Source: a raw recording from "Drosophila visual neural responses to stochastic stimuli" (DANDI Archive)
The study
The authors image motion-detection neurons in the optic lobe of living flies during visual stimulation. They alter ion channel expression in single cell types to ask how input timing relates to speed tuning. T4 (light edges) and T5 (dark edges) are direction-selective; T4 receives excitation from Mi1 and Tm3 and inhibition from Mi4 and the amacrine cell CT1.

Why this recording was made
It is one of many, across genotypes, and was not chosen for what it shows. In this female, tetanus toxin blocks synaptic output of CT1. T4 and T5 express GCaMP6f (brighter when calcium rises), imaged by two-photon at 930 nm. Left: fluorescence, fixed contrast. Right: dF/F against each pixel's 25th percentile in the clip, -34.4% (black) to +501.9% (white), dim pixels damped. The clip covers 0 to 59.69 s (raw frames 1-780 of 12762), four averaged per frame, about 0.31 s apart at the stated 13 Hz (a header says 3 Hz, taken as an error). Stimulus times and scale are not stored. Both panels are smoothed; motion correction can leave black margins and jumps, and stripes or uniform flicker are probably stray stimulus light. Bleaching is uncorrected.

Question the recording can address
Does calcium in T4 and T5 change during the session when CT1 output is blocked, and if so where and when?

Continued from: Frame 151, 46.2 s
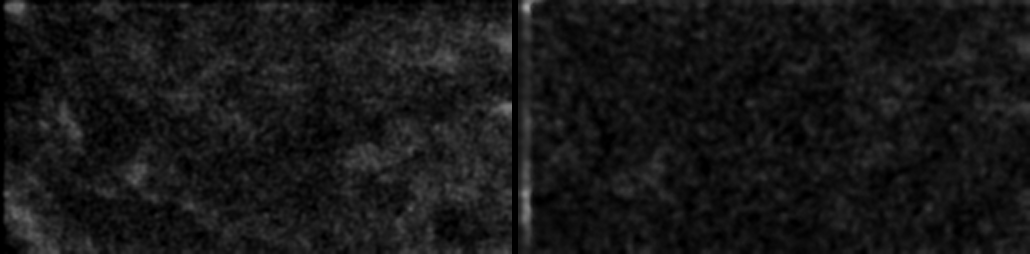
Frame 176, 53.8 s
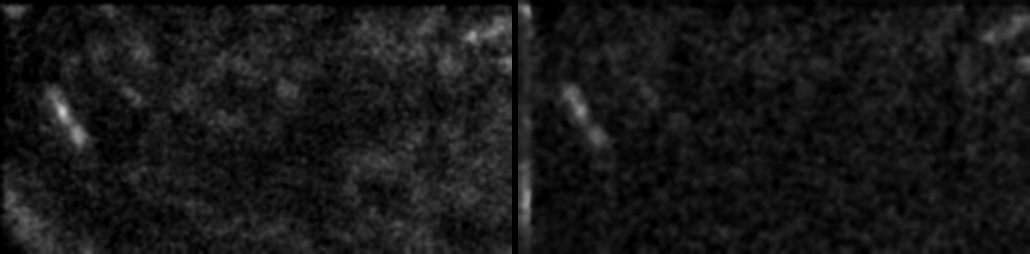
T4/T5 activity resumes after the lull with a weak front that crosses from the far side toward the corner side, the same direction as at 33.5 to 36 s. A diffuse far-side patch responds at 46.5 s, arbors above and around the middle process at 47.1 s, and upper arbors further toward the corner at 47.4 s, each fading as the next rises. The swelling near the corner and its neurite strengthen from 47.1 s and peak at 48.0 s. A continuous thin process in the upper group then leads at 48.6 to 49.2 s, and the elongated cluster at the corner end becomes the strongest responder by 49.5 s, when the swelling has faded. This order probably reflects an edge crossing successive receptive fields, driving these arbors less than the previous sweep did.

The upper process is faint by 52.6 s, but the cluster persists to 53.8 s at about half its peak, dimming and then sharpening again into two foci. That suggests repeated input, with focus changes possibly modulating it. Diffuse far-side upper arbors also rise from about 49 to 51 s, and a far-side upper process peaks near 52.9 s before weakening, too near the margin to exclude movement.

The swelling's return within an ordered sequence weakens my view that it was merely a resting structure changing focus.

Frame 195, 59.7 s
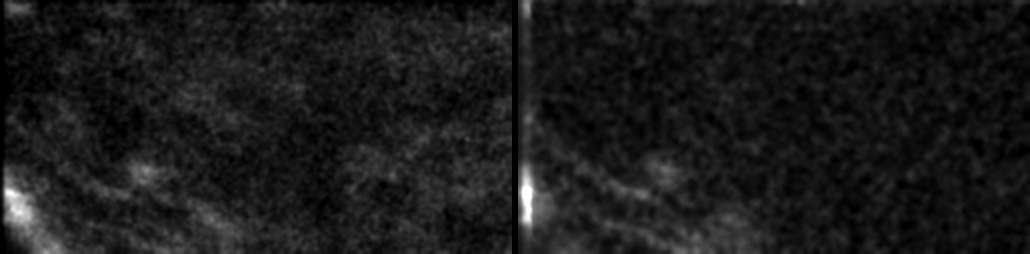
The T4/T5 processes active before 53.8 s quieten, then a thin neurite and swelling near the corner become prominent. The elongated cluster loses most of its dF/F by 54.8 to 55.7 s and is gone by 57.8 s, too slow for one GCaMP6f decay, so its input probably waned gradually or it drifted out of focus. The far-side upper process fluctuates but lasts until 56.6 s, so it outlived the weakening I described.

From 57.5 s the neurite beside the corner patch gains fluorescence and dF/F along its length. The swelling climbs to about 150% at 59.1 s and falls to about 85% by 59.7 s, while the neurite declines less. Diffuse processes nearer the lower edge and the corner patch are still rising in the last frame. This probably reflects renewed local excitation on the corner side, where the fronts at 11.4 and 24 s also began, so the clip may be cutting off the start of another. The margin rim brightens and the far-side process disappears around the time the neurite emerges, so tissue movement contributes. However, the patch brightens as the neurite fades, which leaves room for a calcium change. With CT1 output blocked, activity thus ends the clip local but still changing.

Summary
T4 and T5 compare excitatory and inhibitory inputs that reach their dendrites at different positions and delays, so that calcium rises to motion in a preferred direction. Here CT1, one inhibitory source, should be silenced by tetanus toxin. GCaMP6f shows mostly low calcium at first, with one prolonged elongated cluster, then scattered recruitment from 8.3 s. Four ordered fronts follow. From 11.4 to 12.9 s a strong one runs from the corner side through the middle arbors to the far side, and a weaker one repeats that direction around 24.3 s. From 33.5 to 35.7 s a strong front runs the opposite way, and a weaker one repeats it from 46.5 to 48.0 s. Lulls separate them, and each front probably marks an edge crossing neighbouring receptive fields. The elongated cluster stays raised from 22.8 to 28.0 s and from 49.2 to about 55 s while most neighbours are quiet. A neurite and swelling are active again, peaking at 59.1 s, as the clip ends. Tissue movement probably shapes some details.

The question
The movie answers yes for when and where, but not for CT1's role. T4/T5 calcium rises and falls across most of the imaged neuropil, with medians of the four fronts at 12.3, 24.3, 34.8 and 47.1 s; the best evidence is that peak times are ordered along one axis, with the order reversed in the last two. Two flies carrying control drivers (Mi1 and Tm3, CT1 intact) show fronts at about 12, 24, 34.5 to 35 and 47 s, also reversing direction between the second and third. The fronts are therefore probably locked to a shared stimulus and do not depend on CT1 block. Response sizes cannot be compared, because imaging planes, labelling and stray light differ. The corner patch's rim is an alignment artefact, but its interior follows the population and not the margin position, so it may carry real calcium or indirect signal. Only the first minute is shown, T4 cannot be separated from T5, and stimulus times are missing.

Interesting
1. T4/T5 arbors are swept twice in one direction, then twice in the other, about 11 to 12 s apart. Retinotopic motion following thus survives CT1 block, and control flies show it too. High confidence in the order, moderate in the edge explanation. Test by aligning activity to recorded stimulus position and speed, with receptive-field mapping and controls expressing inactive toxin.

2. The elongated cluster stays raised for over five seconds (22.8 to 28.0 s) and again from 49.2 to about 55 s. A second CT1-block recording, whose layout is so similar that it may be the same neuropil despite its different subject id, shows a matching cluster raised at nearly the same times. That favours stimulus-locked sustained or repeated input over drift; slow calcium clearance or weaker inhibition could add to it. Moderate confidence in the locking, low in any CT1 effect. Test with volumetric imaging, a calcium-independent red marker and the same cells with intact CT1.

3. Strong fronts (12.3 and 34.8 s) alternate with weak ones (24.3 and 47.1 s). In the control flies, background light is higher between the first and second fronts and again between the third and fourth. Strong fronts may therefore be bright edges and weak ones dark edges, so the arbors in this plane could be mostly T4. Low to moderate confidence, since the background shift is not clear in this fly and polarity is not recorded. Test with known edge polarity and T4- or T5-specific labelling.

